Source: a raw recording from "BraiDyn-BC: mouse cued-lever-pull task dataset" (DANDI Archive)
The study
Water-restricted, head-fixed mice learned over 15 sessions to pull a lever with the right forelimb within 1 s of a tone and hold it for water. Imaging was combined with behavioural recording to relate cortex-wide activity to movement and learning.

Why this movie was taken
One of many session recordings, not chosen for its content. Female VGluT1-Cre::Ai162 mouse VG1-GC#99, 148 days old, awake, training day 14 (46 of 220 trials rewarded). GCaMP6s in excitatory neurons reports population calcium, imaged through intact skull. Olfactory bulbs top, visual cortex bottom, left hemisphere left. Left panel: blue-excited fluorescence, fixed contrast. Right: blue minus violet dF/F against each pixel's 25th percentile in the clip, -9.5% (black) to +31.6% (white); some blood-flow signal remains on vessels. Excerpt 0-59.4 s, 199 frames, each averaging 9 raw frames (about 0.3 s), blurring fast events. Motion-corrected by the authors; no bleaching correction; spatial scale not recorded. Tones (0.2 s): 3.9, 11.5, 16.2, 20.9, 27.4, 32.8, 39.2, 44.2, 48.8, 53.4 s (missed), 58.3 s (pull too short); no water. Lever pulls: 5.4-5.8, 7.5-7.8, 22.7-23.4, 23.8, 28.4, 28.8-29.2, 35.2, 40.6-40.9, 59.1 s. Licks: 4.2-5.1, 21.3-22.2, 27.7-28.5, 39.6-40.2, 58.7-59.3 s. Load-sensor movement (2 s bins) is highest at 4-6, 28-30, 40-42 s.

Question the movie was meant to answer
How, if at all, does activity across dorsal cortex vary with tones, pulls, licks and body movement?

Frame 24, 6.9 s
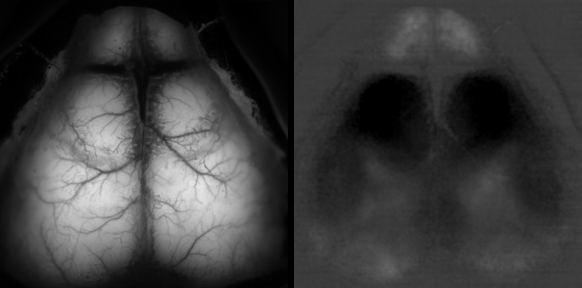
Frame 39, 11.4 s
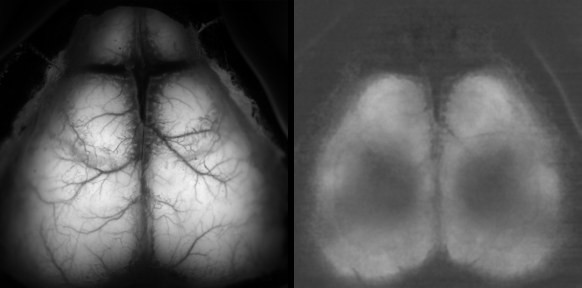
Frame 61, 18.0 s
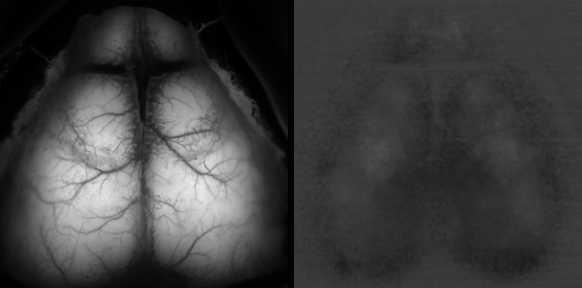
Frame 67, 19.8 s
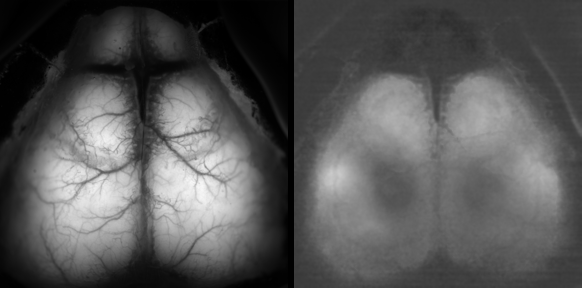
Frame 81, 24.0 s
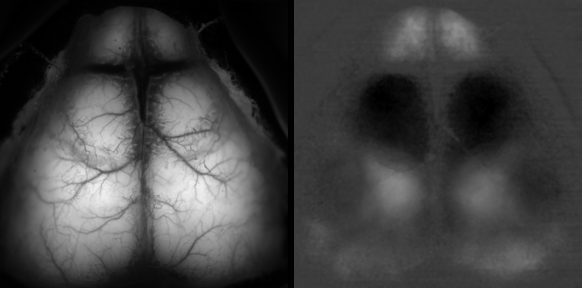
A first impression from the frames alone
The same lateral area is a bright focus in the quiet state and a dim island in the movement state. Seen: at 4.8, 21.9, 28.8, 40.5 and 59.4 s, active parietal, lateral-face and visual cortex surround a paired dim island. At 3.3 and 33.9 s paired bright foci sit at nearly the same places while parietal cortex is low. The notes treat the posterior state as a general rise with frontal loss and do not mention this spared area. Inference: whisker cortex may be excluded or actively held down while limb, trunk and mouth areas are driven, and engaged in quiet bouts, perhaps with whisking. 'Dim' means relative to its surround; the frames do not establish that it falls below baseline.

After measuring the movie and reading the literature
One lateral patch stays dimmer during licking bouts
In this one-minute clip, a patch of side cortex in both hemispheres stays dimmer than its neighbours in all five licking bouts, but the bright spots seen in quiet moments mostly do not sit on it, and the dim patch rarely appears when other recordings are measured the same way.

Two results narrow this finding. With measuring sites fixed from this clip, the dim lateral island appears in only 4 of 37 lick bouts of four other movies, no more than shifted times give. And whisker identity, whisking and inhibition could not be tested here: no atlas transform, whisker map, face video or spikes.

Within this clip the island is real. In 5 of 5 lick bouts, on both sides, the posterolateral patch is dimmer than mouth, parietal and posterior cortex, in corrected and in blue signal alone; shifted bout times match this in about 1.5% of cases, an optimistic figure because the sites were chosen on some of these frames. It is absent in 2 of 2 pulls without licks. At 4.8 s the island is at 6%, mouth cortex at 17-20% and parietal at 21-25%. Blue ratios between frames, which need no baseline, agree. Four of the five bouts also contain pulls, so licking and other movement are not separated.

The quiet foci are also real, but they are mostly not the same place. Focus and island overlap by 0.04-0.31 against 0.62-0.68 between the two clear foci. At 4.8 s the focus site is still at 13-15%; in the clear focus frames the island core is at 0.5-2.7%. Yet the separation is not clean: 11 of 19 quiet bilateral peaks lie on the focus side in both hemispheres, 2 on the island, 6 mixed, and the two contrast traces correlate 0.88. In three other movies the overlap is about 0.5-0.66.

Suppression is not shown. From pre-lick level the island clearly falls in 1 of 5 bouts, slightly in 1, is flat in 1 and rises in 2, always above clip baseline.

Could processing make it? The simple blood-flow subtraction, the baseline and clipping do not account for it, because blue, baseline-free and unsaturated measures agree. Averaging to 0.3 s could hide brief responses, and lateral skull optics could weaken them. A one-minute excerpt could over-represent a session-specific behaviour.

A weaker property does recur: after removing the global mean, the island site opposes parietal cortex in 4 of 5 other movies and is reversed in #129; at rest the mouth site opposes equally, so it is not selective.

The passages read of the source paper do not describe this; Fig. 7c could not be viewed. The nearest opened paper, PMC10592480, reports selective limb and mouth activation with behaviour and strong resting activity in lateral somatosensory cortex. What remains new is a local detail of one clip.

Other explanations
1. One whisker zone that switches, its edge shifting with neighbour brightness. For: traces correlate 0.88; 2 of 19 quiet peaks lie nearer the island on both sides and 6 are mixed; IoU 0.49-0.66 in #99 day 4, #125 and #127. Against: IoU 0.04-0.31 here; frame 17 focus site 13-15% against island about 6%. About 20%.
2. Active holding-down of whisker cortex. For: a clear fall in 1 of 5 bouts, small in another; blue 199 over 190 is -0.2/-3.2%. Against: flat or rising in 3 of 5; above clip baseline in 5 of 5; slow GCaMP6s and 0.3 s averaging allow passive decay. About 7%.
3. Blood flow, baseline, projection or display. Against: the blue signal gives 5 of 5, baseline-free ratios agree, island windows are unsaturated, both sides agree. For: blue still contains absorption; skull and dim-pixel damping affect the lateral edge; the parietal patch is clipped, so its lead is a lower bound. Below 8%.
4. Excerpt chance and site selection. For: sites chosen here, one minute, 4 of 37 elsewhere. This does not remove the 5 of 5 but may make it peculiar to this session's behaviour.

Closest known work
Nearest opened: PMC10592480 (passages), wide-field calcium in awake mice. Same: selective mouth, forepaw and hindpaw activation with behaviour (grooming, locomotion); bilaterally symmetric resting fluctuations, strongest in anterior lateral frontal, lateral somatosensory and visual cortex; locomotion suppresses frontal variance and fine patterns elsewhere. Differs: wheel running and grooming; the passages read name no dim lateral patch in licking bouts and no focus displaced from it. What is left as new is only that local detail, in one clip.
PMC10120783 (opened, passages): lateral parietal nodes, likely barrel cortex, change functional connectivity at locomotion start. Differs: connectivity, no spared patch.
PMC8285666 (opened, passages): whisker stimulus excites whisker cortex and transiently deactivates tongue/jaw cortex. Differs: stimulus-driven, reverse direction.
PMC7332290 (opened, passages): hindlimb, ALM and barrel signals in a licking task; barrel lacked the mouse-specific behaviour coupling seen in the other two. Differs: no such map noted.
Search summaries only: PMC7026117 (limb and barrel spontaneous motifs); PMC6565743 (barrel neurons increase in running with whisking, opposite in sign).

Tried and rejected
- Closed-pit detector over all frames as a state marker: too weak.
- Local-contrast correlation as proof of opposition: retrosplenial and left/right posteromedial control sites gave -0.7 to -0.8 from filter geometry, so replaced by global-mean removal with a circular-shift test.
- PC1 of local contrast shows parietal versus lateral opposition in most movies but does not separate focus from island.
- General claim across mice: rejected by 4 of 37.
- My earlier statement that surrounding zones rise 12-25%: too broad. In the three blue pairs taken from a quiet frame, 17/12, 98/90 and 136/130, parietal L rises 20-25% and mouth L 13-15%; in 199/190 they rise 12 and 6%.
- A clean two-subfield claim: weakened, since only 11 of 19 quiet peaks fall on the focus side bilaterally.
- 33.6 s (frame 113) is only a faint focus; 33.9 s (frame 114) is the clear one.

